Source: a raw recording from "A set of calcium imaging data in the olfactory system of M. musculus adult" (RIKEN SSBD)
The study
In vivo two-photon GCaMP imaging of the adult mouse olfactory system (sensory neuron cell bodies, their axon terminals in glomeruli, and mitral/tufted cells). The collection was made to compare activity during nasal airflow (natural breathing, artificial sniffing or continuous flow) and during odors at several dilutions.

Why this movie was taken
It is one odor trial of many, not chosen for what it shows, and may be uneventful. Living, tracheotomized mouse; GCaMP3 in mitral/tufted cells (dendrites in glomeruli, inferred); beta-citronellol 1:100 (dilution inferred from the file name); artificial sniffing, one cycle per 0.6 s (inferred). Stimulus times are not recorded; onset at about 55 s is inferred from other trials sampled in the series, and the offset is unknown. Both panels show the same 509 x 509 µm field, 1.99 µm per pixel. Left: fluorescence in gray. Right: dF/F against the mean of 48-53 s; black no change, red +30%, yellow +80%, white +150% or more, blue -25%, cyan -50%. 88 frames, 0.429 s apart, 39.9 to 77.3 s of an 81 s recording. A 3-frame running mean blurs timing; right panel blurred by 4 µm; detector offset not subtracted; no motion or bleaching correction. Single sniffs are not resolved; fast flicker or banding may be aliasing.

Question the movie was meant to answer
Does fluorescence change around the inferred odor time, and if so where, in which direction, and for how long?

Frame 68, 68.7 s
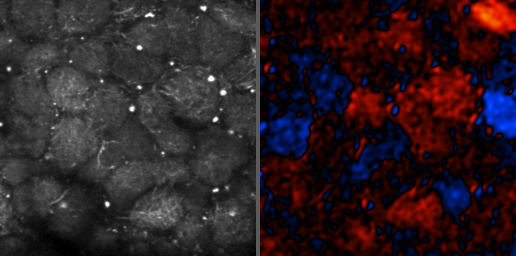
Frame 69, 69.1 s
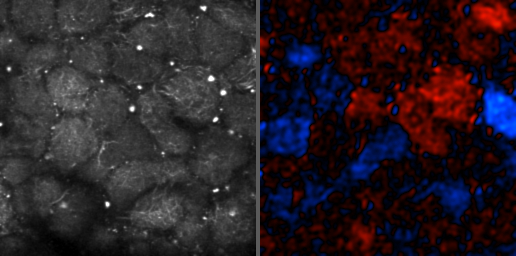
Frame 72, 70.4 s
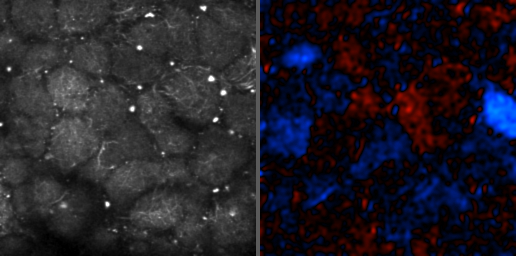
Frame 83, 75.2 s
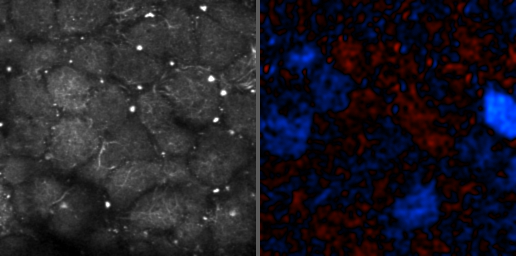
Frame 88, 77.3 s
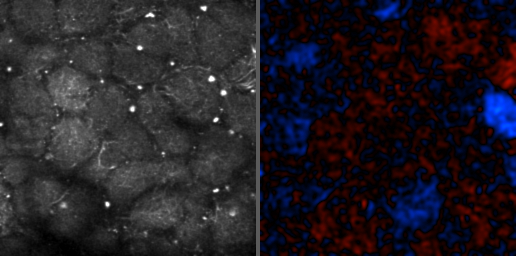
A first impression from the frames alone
Post-odor undershoot tracks how far each glomerulus faded during odor, not how strongly it responded. Seen: the right-edge glomerulus, which lost about three quarters of its response during odor, dips deepest (about 20-29% low to the end). The small upper-left tuft lost about half and dips about 15-20%. The central and strand-rich tufts faded less and dip about 8-12%. The upper-right corner, the strongest responder, faded little and hardly undershoots, and the lower-left tuft kept about 70% and returns to rest. Inference: one slow process in each glomerulus, such as adapted sensory axons or built-up presynaptic inhibition, could cause both the sag and the later loss of ongoing drive. Firing-driven after-hyperpolarization alone should follow total response and fits poorly. The upper-centre glomerulus (faded by nearly half, no clear dip) and the patch below the strand-rich one are exceptions. There are few glomeruli, and the relation was noticed after the fact. Post-odor suppression itself is known; the rank relation is the point.

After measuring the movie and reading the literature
Post-odor dips are real; fade rule unproven
After a smell of about 12 seconds, 4 of 13 responding units in one mouse's olfactory bulb fell clearly below their resting level in all three trials, but how far each fell was not reliably predicted by how much its response had faded during the smell.

The decisive tests, other odors and dilutions, other mice and sensory-terminal imaging, could not be run. Three trials of one odor in one field can show only whether the pattern repeats and whether the proposed ranking holds beyond the glomeruli that suggested it.

Beta-citronellol excites about a dozen glomeruli for some 12 s. When it stops, 4 of 13 responders fall more than 10% below rest in all three trials: right edge, upper left, strand-rich and one on the lower right edge. In this trial they drop 35, 18, 12 and 21% on the left panel, or about 27, 14, 9 and 13% by my approximate reading of the right panel, because an unknown black level inflates the left. The same measurement before odor never exceeds 6.7%. Drift is under one pixel, and dip ranks repeat at 0.95-0.97. The running mean and blur cannot produce a dip lasting about 8 s; panel scaling changes its size, not its presence. Dips below about 9% remain marginal.

The first reader proposed that dip depth follows how far each glomerulus had faded, not how strongly it responded. In the six named glomeruli it does (rho 0.94). In seven other responders it does not (0.04); over all thirteen rho is 0.41, p=0.16, significant in none of three trials, nor under other windows, scalings, ROI sizes or the right-panel decode. One patch fades by over half and barely dips; another fades by 80% and dips about 10%; a barely excited glomerulus dips 10-13%.

Several results speak for the rule. The sign is positive in every all-13 variant and the bootstrap interval reaches 0.85. Partial correlation given resting brightness rises to 0.65 when dark glomeruli are dropped, and one trial without two slowly decaying glomeruli gives p=0.035. Within glomeruli, fade and dip rise together across trials (r=0.33, p=0.04), though this becomes -0.24 after subtracting quiet controls. That test is therefore inconclusive.

'Not how strongly it responded' is also fragile: without those two slow glomeruli, peak predicts the dip (rho 0.65). Resting brightness predicts it at 0.60. All are after-the-fact correlations.

I conclude that repeatable, glomerulus-specific post-odor depression is seen; the fade rule is unproven; cause is untested. Shared input adaptation, limited resting drive, after-hyperpolarisation and lateral inhibition all remain open. The nearest paper opened, PMC13066794, already reports post-odor suppression of excited mouse mitral/tufted glomeruli; adapting input (PMC8059884) and uneven resting activity (PMC13116878) are known too. The dataset's own paper was not available to read.

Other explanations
1. One slow process causes fade and dip (first reader). For: six named, rho 0.94; positive sign throughout; the partial and within-glomerulus results above; N may be a small response that faded fully and then dipped. Against: other seven rho 0.04; I and J; in L fade fell 0.54, 0.45, 0.28 while the dip stayed 21, 23, 21%, a single glomerulus at the frame edge. About 20% as a general rule; plausible for A alone.
2. Dip limited by resting activity. For: resting brightness predicts dip at rho 0.60, p=0.03 (0.40-0.69 over variants). Against: brightness also reflects expression, depth and offset; bright control c1 does not dip; L is dim and dips; with linear detrending p=0.18; not corrected for multiple tests. About 30% as a contributing factor.
3. After-hyperpolarisation scaling with response. For: leaving out the slowly decaying E and J, peak gives rho 0.65, p=0.03 and absolute fade 0.80, p=0.003. Against: that exclusion is after the fact; all-13 peak rho 0.16. About 20% as a contributing factor.
4. Lateral or network-wide suppression, mixed with slow baseline drift. For: N and O stay low after odor, and their resting level fell 15-17% from the first- to the last-numbered trial. Cannot be excluded for small dips.
5. Motion, focus, bleaching, clipping. Against for the four clear dips: sub-pixel drift, pre-odor null at most 6.7%, controls near zero, glomerulus-shaped outline, about 0.1% saturated pixels. Possible for dips under about 9% and for dark bottom-edge patches.
These percentages are separate contributions and need not sum to 100.

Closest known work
Nearest: PMC13066794 (opened). Mouse mitral/tufted glomeruli, two-photon GCaMP6f, awake, 5 s odors; ON and OFF patterns are anticorrelated, in part because ON-responding glomeruli are suppressed after odor, for seconds or longer. Same: long, glomerulus-specific post-odor suppression of responders. Different: awake; no fade-versus-dip relation in the passages read. What is left as new here is only a fade-dip rank relation, and it is not established.
PMC8059884 (opened): glutamate input to mitral/tufted dendrites is diverse, often adapting; suppressed calcium usually goes with reduced glutamate, and input adaptation is named as a possible cause. No dip-fade test in the passages read.
PMC5719977 (opened): mitral cells adapt to about 60% over long odors; adaptation correlates with initial strength.
PMC4585128 (opened): 30 s odor lowers later responses for minutes; title and abstract point to reduced peripheral input.
PMC8474650 (opened): the bulb adds adaptation beyond its input; heterogeneous output.
PMC13116878 (opened): resting glomerular activity is uneven, stable, partly airflow-driven.
PMC3610170 and PMC4672005 (opened): adaptation within odor; no matching post-odor analysis in the passages read.
PMC6581506 (abstract only): slow presynaptic adaptation in fly; a lead.

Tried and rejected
Detrending, control subtraction, scaling by rest or by peak, early and late windows, smaller and larger ROIs and the right-panel decode: none made fade significant over all 13. Exclusions did in one case (main without E and J, p=0.035). Jackknife rho 0.25-0.60. Withdrawn from my first draft: that within-glomerulus changes show fade and dip to be separate; the sign depends on control correction. Pre-odor fluctuation was too noisy and running-mean filtered to measure ongoing activity.

